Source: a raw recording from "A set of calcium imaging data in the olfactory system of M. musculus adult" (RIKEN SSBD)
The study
The authors use in vivo two-photon GCaMP imaging at several levels of the adult mouse olfactory system (sensory neuron cell bodies, their axon terminals in glomeruli, mitral/tufted cells) to compare activity during nasal airflow and during odors at several dilutions.

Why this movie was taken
It is one trial of an odor series, not chosen for what it shows. The mouse is tracheotomized, with artificial sniffing (one cycle per 0.6 s, inferred). GCaMP3 reports calcium in mitral/tufted cells, inferred to be dendrites in glomeruli. Odor: methyl benzoate, 1:100 (from the file name). Stimulus times are not recorded; onset near 55 s is inferred from signal timing in sampled trials; offset is unknown. Both panels show the same 509 x 509 µm field (1.99 µm per pixel). Left: fluorescence, gray. Right: dF/F against the mean of 48-53 s; black no change, red +30%, yellow +80%, white +150% or more, blue -25%, cyan -50%. 88 frames, 0.429 s apart, 3-frame running mean, 39.9-77.3 s of an 81 s recording. Too slow to resolve sniffs; flicker or banding may be aliasing. Blurred (4 µm); no motion, bleaching or detector-offset correction.

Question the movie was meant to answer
Does mitral/tufted cell calcium change around the odor period, and if so where, when and in which direction?

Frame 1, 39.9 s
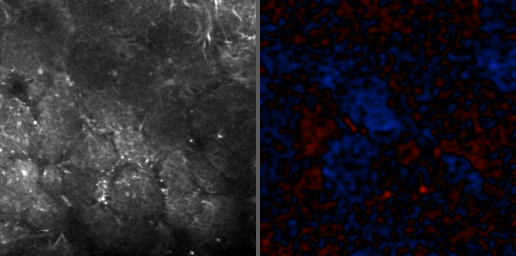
Mitral and tufted cells, the output neurons of the olfactory bulb, are probably being imaged here through their apical dendritic tufts. Each tuft fills a glomerulus, where sensory axons expressing one receptor type release glutamate onto it. Periglomerular and short-axon cells shape that input through inhibition, and the output goes to olfactory cortex. GCaMP3 reports calcium entering the dendrites during synaptic drive and spiking. In this field, textured, rounded domains roughly 100 µm across, separated by darker borders, fit glomeruli packed side by side; the dimmer areas may express less indicator or lie at a different depth.

The odor has probably not arrived yet, but the circuit need not be silent: in other work, nasal airflow alone drives some sensory neurons, which are mechanosensitive, so artificial sniffing can sustain activity. Methyl benzoate could therefore raise calcium in some glomeruli and, by recruiting inhibition or suppressing receptors, lower it in others.

Calcium now sits close to its later pre-odor reference. One central domain and its neighbours are modestly below it, while an adjacent domain is slightly above. These glomerulus-sized differences suggest slow ongoing fluctuation, perhaps sniff-locked activity aliased by slow sampling; the fine speckle is within noise.

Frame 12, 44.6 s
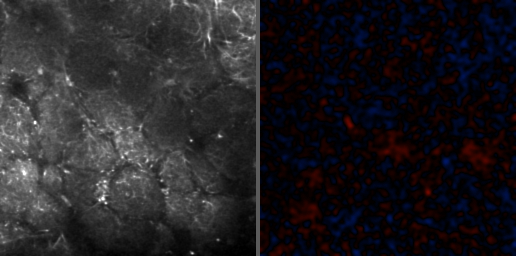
Before the probable odor onset, mitral and tufted cells are already active, and their dendritic calcium rises and falls glomerulus by glomerulus. A central, brightly textured glomerulus rises by only about 10-15% at 40.8 s, is nearly back to reference at 41.6 s and rises again at 43.8 s, this time with its neighbour. Between those peaks, at 42.5-42.9 s, a different glomerulus is up by a similar amount. By 44.6 s only faint elevations remain.

Because each rise fills a whole glomerulus but the timing differs between glomeruli, a common change in brightness is unlikely. Two other trials of the same odor do not repeat this sequence, so it is probably ongoing activity rather than anything tied to the stimulus. The cells sharing a glomerulus are probably firing together: in other work, gap junctions and glutamate spillover synchronize sister mitral cells, and external tufted cells burst and can recruit them. Airflow-driven sensory input, intrinsic bursting or both could trigger this. The frame averaging blurs onset and decay, and sniff aliasing may contribute, so these changes set the background an odor response must exceed.

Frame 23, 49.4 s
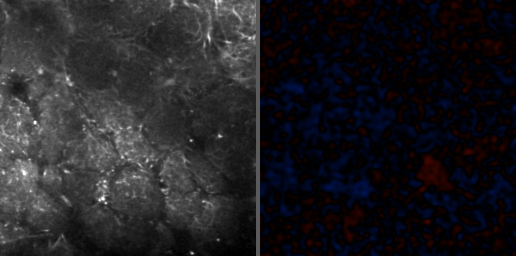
Mitral and tufted cells are still cycling through glomerulus-specific activity with no sustained change, as expected before odor onset. At 46.8 s dendritic calcium is up in several central and neighbouring glomeruli together, so this background can also span a group. The dim domain beside them, holding a cluster of bright puncta, is nearly 10% below reference from 46.3 to 47.6 s and dips again at 49.4 s. Lateral inhibition through short-axon and periglomerular cells could produce that opposition, but so could independent timing.

The clearest exchange comes last. At 48.5 s the central textured glomerulus is up while a nearby one is down; by 49.4 s the first is back at reference and the second is roughly 5-10% above it. Such reversals within a second fit local bursts, or aliased sniff-locked activity with different phases. A compact patch about 26 µm across peaked near 20% at 45.5 s, the strongest burst in this interval, and faded within about a second; it is perhaps a small glomerulus or a few cells.

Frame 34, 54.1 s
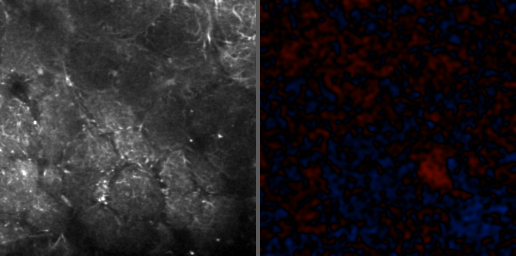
Mitral and tufted cells are still in their pre-odor pattern, and the same glomeruli are re-engaged rather than new ones recruited. The textured glomerulus that was up at 49.4 s stays up at 50.2 s with its neighbours, falls slightly below reference by 51.1-51.9 s, then climbs again to roughly 10% at 54.1 s. A domain on the other side of the field is up at 50.2 s, down at 51.1 s and faintly up at 53.2 s.

The return of one glomerulus at similar strength suggests that its sister cells burst together repeatedly, probably through external tufted cells or airflow-driven input. If sniffs really come every 0.6 s, simple aliasing should repeat about every 1.5 s, so this slower recurrence is harder to explain that way.

At 54.1 s a dim neighbouring domain drops by 5-10%, which could be lateral inhibition. It was up at 50.2 s, however, and the reference averages over such bursts, so it may simply be between bursts. The latest rise alone is not evidence of odor.

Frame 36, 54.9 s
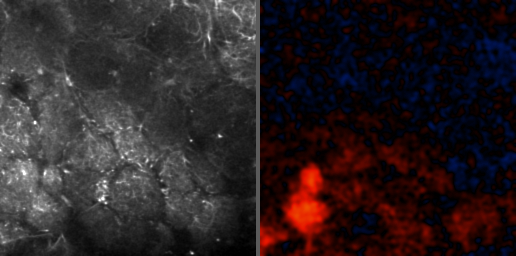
Methyl benzoate has probably now reached the nose, and mitral and tufted cells in selected glomeruli are responding. Two adjoining glomeruli, roughly 40 and 75 µm wide, were only 5-10% raised at 54.5 s. By 54.9 s their dendritic calcium is roughly 35-40% above reference, at least twice any earlier burst. The same pair is among the first to respond in two other trials of this odor, which makes a chance burst very unlikely. Receptor axons with high affinity for the odor probably release glutamate there, and external tufted cells may amplify it. The frame averaging may smear the onset earlier by a frame.

A weaker rise spreads across neighbouring glomeruli and includes the dim domain that was low at 54.1 s. This could be less sensitive receptors recruited by a fairly strong odor, though scattered fluorescence may add to it. The textured glomerulus active just before no longer stands out.

The far half of the field has not measurably changed, so lateral inhibition has not spread there. Persistence over the next sniffs will test the odor interpretation.

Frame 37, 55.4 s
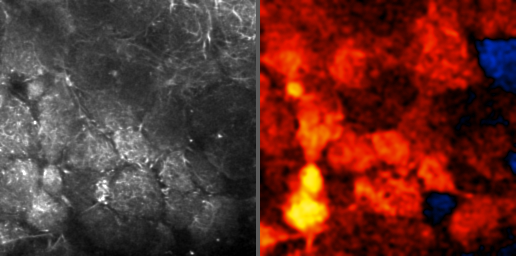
Methyl benzoate is now very probably driving the bulb: mitral and tufted cells in many glomeruli raise their dendritic calcium together, far beyond any pre-odor burst. The first two responders more than double their rise, to about 90% above reference. A line of glomeruli beyond them reaches about 35-45%, and a round structure about 26 µm across, perhaps a small glomerulus or a tufted cell body and the site of the brief burst at 45.5 s, reaches about 65%. The early responders may have the most sensitive receptors, with weaker-affinity ones crossing threshold as odor accumulates.

Calcium falls in two glomerulus-sized domains, by about 5-15%, while adjoining glomeruli rise. Their sharp borders suggest loss of ongoing activity: activated neighbours could suppress it through short-axon and periglomerular cells, or their own sensory input could drop. In other work, suppressed mitral/tufted calcium was nearly always accompanied by reduced glutamate input [PMC8059884], which favours a loss of drive.

Much of the far half, flat at 54.9 s, has now risen, so broad inhibition there is unlikely.

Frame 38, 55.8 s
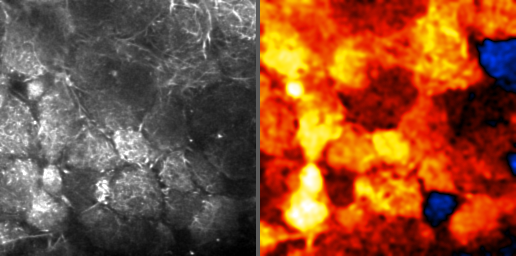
Mitral and tufted cells are still ramping up to methyl benzoate, and the response is deepening within the same glomeruli more than it is recruiting new ones. The two first responders reach about 120-150% above reference, and the small round structure, at about 65% one frame earlier, has caught up with them. Several glomeruli that stood at 25-45% now reach 65-95%. Receptor input probably grows over successive sniffs while calcium accumulates in the tufts, though GCaMP3's slow rise and the frame averaging stretch this ramp.

A sharply bordered domain about 150 µm across, perhaps more than one glomerulus, rises only about 15% although strong responders surround it. Its receptors probably bind the odor poorly, and scattered fluorescence could explain that small rise.

Calcium falls further in the two suppressed glomeruli, to roughly 10-20% below reference, and a third domain at the field's edge joins them. Scattered light would mask such falls, so they support real suppression, by lateral inhibition or reduced sensory input.

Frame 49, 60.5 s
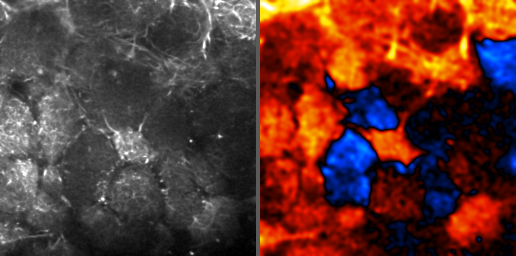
Mitral and tufted cells pass from broad recruitment into a sparser pattern, with suppression widening as excitation fades. Response peaks differ a little: nearly all responding glomeruli are strongest between 56.2 and 57.1 s, some at or above 150%. The two first responders then decline to roughly 25-35% by 60.5 s, while some tufts and thread-like processes, probably dendrites, at the field's margin stay much higher. Receptor adaptation, presynaptic inhibition of sensory axons or odor removal could explain the decline.

One glomerulus beside the bright textured one reverses sign: its calcium peaks near +50% at 56.2 s, crosses reference by about 57.9 s, is near 15% below it at 58.8 s and roughly 20% below by 60.5 s, deeper in places. Its textured neighbour remains excited, decaying from about 95% to 40%, so odor removal alone is a poor explanation. Local inhibition may overtake excitation there, but lost receptor drive or post-burst hyperpolarization could do the same.

The weakly responding domain from 55.8 s splits sharply, one part falling to roughly 15% below reference, which supports it being more than one glomerulus.

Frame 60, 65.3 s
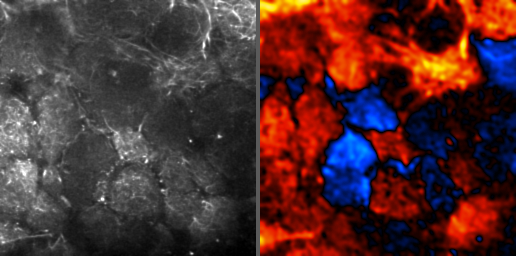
Mitral and tufted cells have settled into a slowly changing state in which excitation keeps fading but suppression holds. Dendritic calcium falls gradually in the textured glomerulus, from roughly 40% to 15-20% above reference, and in the first two responders' half of the field. One thread-like process, probably a dendrite, loses most of its rise by about 63 s. A fibrous region nearby instead holds near 55-60%, so its cells probably still receive drive. GCaMP3 fluorescence decays within about a second [PMC4630588], so indicator kinetics alone cannot explain such persistence; odor still in the airflow or sustained circuit activity could.

The strongly suppressed glomeruli stay about 20-30% below reference although the textured neighbour's response more than halves. Their suppression therefore does not simply track that neighbour's output, which weakens my emphasis on local inhibition; reduced receptor input or inhibition from a wider pool fits as well. Small patches bordering fading responders also slip below reference, perhaps unmasked as excitation and scattered light decline.

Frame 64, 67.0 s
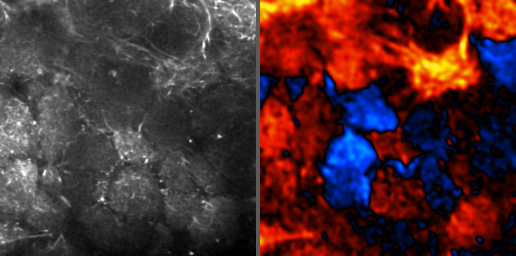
Mitral and tufted cells hold most of the late pattern, and excitation is still ebbing slowly rather than switching off. Several excited glomeruli lose about 5 points each. The elongated glomerulus bordering the strongly suppressed one drifts from roughly 20% to 10-15% above reference, a step no larger than pre-odor bursts, while the glomerulus on its other side stays near 30% and the fibrous region near 60-65%. Sister cells probably share a fading receptor input, so each glomerulus declines as a unit. Receptor adaptation, presynaptic inhibition or a lull in background bursting would all look like this.

The suppressed glomerulus stays about 20-30% below reference while this neighbour's excitation falls, as it did beside the fading textured one. That again favors reduced sensory drive or inhibition from a wider pool over control by one neighbour. The weak dips in the dim far half remain within noise.

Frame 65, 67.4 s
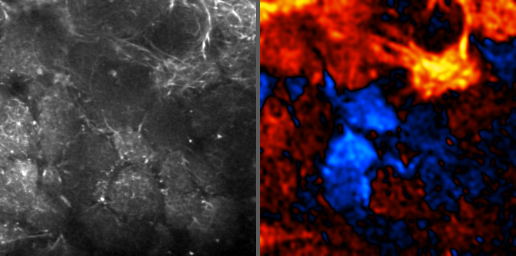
Mitral and tufted cells across the field now change together: excited glomeruli lose calcium within one frame while some suppressed or quiet ones gain it. The small textured glomerulus wedged against the two suppressed ones falls from roughly 12% above reference to slightly below. The first two responders and glomeruli on both sides of the field lose about 10-15 points. The fibrous region rises from about 67 to 76%, and a suppressed domain at the field's edge rises from roughly 22% to 12% below reference.

Pre-odor bursts were smaller and scattered in time, so this is not background activity. Two other trials of the same odor change in the same frame and in the same glomeruli, which points to a timed stimulus event, most likely methyl benzoate leaving the airflow about 12.5 s after it arrived. Receptor axons would then stop releasing glutamate onto excited tufts, while cells held down during the odor are freed. Uniform dimming cannot produce opposite changes. The central suppressed glomeruli do not recover, so suppression is not governed by one common pool.

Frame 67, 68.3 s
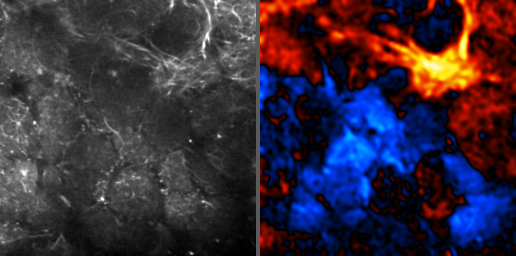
Mitral and tufted cells complete a field-wide switch that probably marks the end of the odor. Within about a second roughly half of the field loses calcium. The two first responders swing from about 10% above reference to over 20% below, as do two adjoining domains near the field's edge. The wedged textured glomerulus falls as far and merges with the strongly suppressed pair, and the elongated glomerulus returns to about zero. Cells that were most excited thus end below their pre-odor level, perhaps because adapted receptors also lose their airflow-driven activity, or because inhibition outlasts the input.

Other cells do the opposite. The suppressed edge domain climbs from 22% below to nearly 10% above reference, a suppressed glomerulus beside the falling pair reaches about 10% above, a dim domain gains 15 points and the fibrous region climbs to nearly 80%. Rebound after inhibition or release from it could give such off-responses; in other work some juxtaglomerular neurons respond to odor offset [PMC3578271].

These opposing, sharply bordered changes argue against dimming. Two other trials repeat the map of change almost exactly, and isolated puncta stay sharp, so neither background bursts nor a chance shift of focus explains it.

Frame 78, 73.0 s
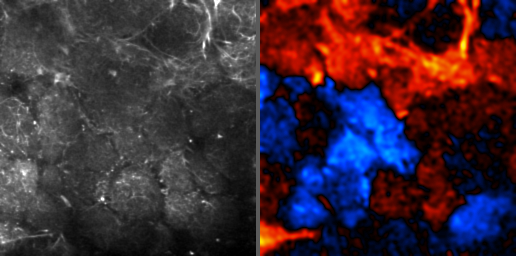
Mitral and tufted cells are in a slow post-odor phase in which lasting suppression and delayed activity coexist. In the central suppressed group, calcium stays about 20-35% below reference for nearly 5 s, and the wedged glomerulus does not recover. The first two responders also stay about 25% down. That favors lasting inhibition or lost sensory drive over a pause between bursts. One of the two edge domains that fell at 67.8 s climbs back to about zero, whereas its partner stays low, so recovery is local.

The domain that was suppressed during the odor at the field's edge has overshot to about 15-20% above reference. Another dim domain, next to the suppressed group, rises from about zero to roughly 30%, mostly after 71.3 s. Its cells could be rebounding from inhibition or receiving late input.

The fibrous region peaks near 90% at 68-69 s and then fades to roughly 60%. Threads vanish there, a curved process disappears elsewhere and other threads sharpen. Two other trials repeat these changes at the same times, while isolated puncta stay sharp, so they more probably reflect calcium in individual dendrites than slow focal drift, although tissue movement tied to the stimulus cannot be excluded.

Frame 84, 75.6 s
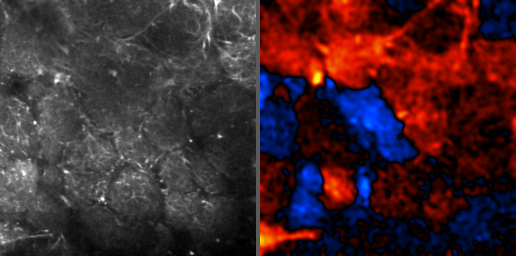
Mitral and tufted cells in part of the suppressed group now recover, each glomerulus on its own schedule. A small glomerulus at the group's margin, in the lower part of the domain that switched to suppression during the odor, climbs steadily from about 10% below reference at 73.0 s to roughly 40% above by 75.6 s. Next to it, the strongly suppressed domain returns from about 30% below reference to near zero, mostly after 73.9 s, while the other central domain stays about 25% low. The wedged textured glomerulus recovers only partly, to about 15-20% below. The low edge domain recovers partly too.

This weakens my 73.0 s case for lasting inhibition or lost drive across the group. Returning airflow-driven input, release from local inhibition or rebound firing could restore calcium, and different receptor inputs could set the different timing.

The same glomeruli recover at about this time in two other trials, the small one more weakly, so this is a delayed, stimulus-timed sequence rather than a chance burst or random drift. Fine processes sharpen inside the recovering domains, probably as their cells become active. The fibrous region fades to roughly 30-35% in the same way, so its off-response is ending.

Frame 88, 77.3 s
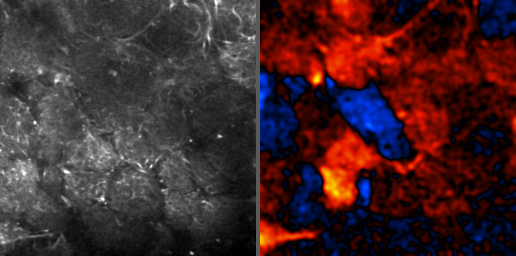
Mitral and tufted cells in two adjoining glomeruli are becoming strongly active late in the trial, so part of the suppressed group is overshooting rather than merely recovering. The small marginal glomerulus climbs steadily from about 40% to 60-70% above reference, beyond the pre-odor bursts. From 76.4 s, the textured domain bordering it rises as a unit, from roughly 5-10% to 35-40%. Other trials of this odor show the same pair rising at the same time, though the small glomerulus reaches only about 20-30%, so a chance burst is unlikely. Renewed airflow-driven input or rebound from inhibition could drive this; the staggered start suggests separate inputs, or spread through local circuits.

The large suppressed domain stays about 20% low next to the rising one, with the wedged glomerulus still slightly low beyond it, so any release is selective. The suppressed first responders, on the small glomerulus's other side, ease to about 10-15% below reference, while excitation across the far half fades slightly.

A rise this fast, filling a domain at a repeatable time, favors calcium over slow drift, although threads still sharpen at the border. Suppression has therefore outlasted the main response in some glomeruli while others reactivated.

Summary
Mitral and tufted cells receive glutamate from odor-receptor axons in glomeruli, where periglomerular and short-axon cells inhibit them locally. From 39.9 to 54.1 s, their dendritic calcium rose and fell glomerulus by glomerulus, mostly by about 10% and at most about 20%, probably through airflow-driven input or intrinsic bursting. At 54.9 s, two adjoining glomeruli rose to 35-40%, beyond these bursts, and by 55.4 s many others joined. Most peaked at 56.2-57.1 s, some near or above +150%, probably as methyl benzoate input built up. Calcium meanwhile fell in sharply bordered glomeruli, by about 10-20% at 55.8 s. One neighbouring glomerulus turned from about +50% to 15% below reference by 58.8 s.

From 60.5 s, excitation became sparser and faded slowly. At 67.4-68.3 s the map switched, probably at odor offset: excited glomeruli, including the first responders, fell by 20-40 points to below reference, while suppressed or quiet ones rose. After 73 s, some suppressed domains recovered separately; one part reached 60-70% above reference at 77.3 s while a neighbour stayed low. Inhibition, receptor suppression, adaptation and odor clearance could all contribute, and the movie cannot separate them. In other work, suppressed mitral/tufted calcium usually accompanied reduced glutamate input [PMC8059884].

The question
Yes, for timing, place and direction. Calcium changes near the inferred odor onset, in both directions. Increases begin in two glomeruli at 54.9 s and cover much of the field at 55.4-55.8 s. Decreases appear in selected glomeruli by 55.4 s and form sharp domains by 60.5 s, where the raw image also dims. A second reorganization starts at 67.4 s, about 12.5 s later, again in both directions.

Two other trials of the same odor repeat the onset, the 67.4 s switch and the late rises in the same frames or nearly so and in the same glomeruli, whereas pre-odor fluctuations do not repeat. The changes are therefore timed to the trial, and methyl benzoate is their likely cause. Without recorded stimulus times or an air control, the odor cannot be separated from an airflow or valve event, odor offset at 67.4 s remains an inference, and sniff coupling is unresolved.

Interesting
1. One glomerulus switched from excitation to suppression while its textured neighbour stayed excited (56.2-60.5 s). It did so in all three trials, so the switch is certain; the mechanism is not. Delayed local inhibition could overtake its input, or its receptor drive could fall. Imaging sensory axons and mitral/tufted dendrites together while blocking GABA receptors would test it.

2. A domain suppressed at 60.5 s became strongly active by 77.3 s, while an adjoining one stayed low, in every trial. This could be rebound, selective release from inhibition or returning airflow input, about 6-10 s after the probable offset. I am fairly sure it is activity. Recording odor offset, changing odor duration and stopping airflow late would separate these.

3. Threads in the fibrous region stood out at 68.3 s but not at 54.9 or 77.3 s. They did so at the same time in all three trials, and isolated puncta stayed sharp, so calcium within individual dendrites, probably an off-response, is more likely than random focal drift. Tissue movement tied to the stimulus remains possible. A calcium-insensitive red marker with fast volume imaging would distinguish them.

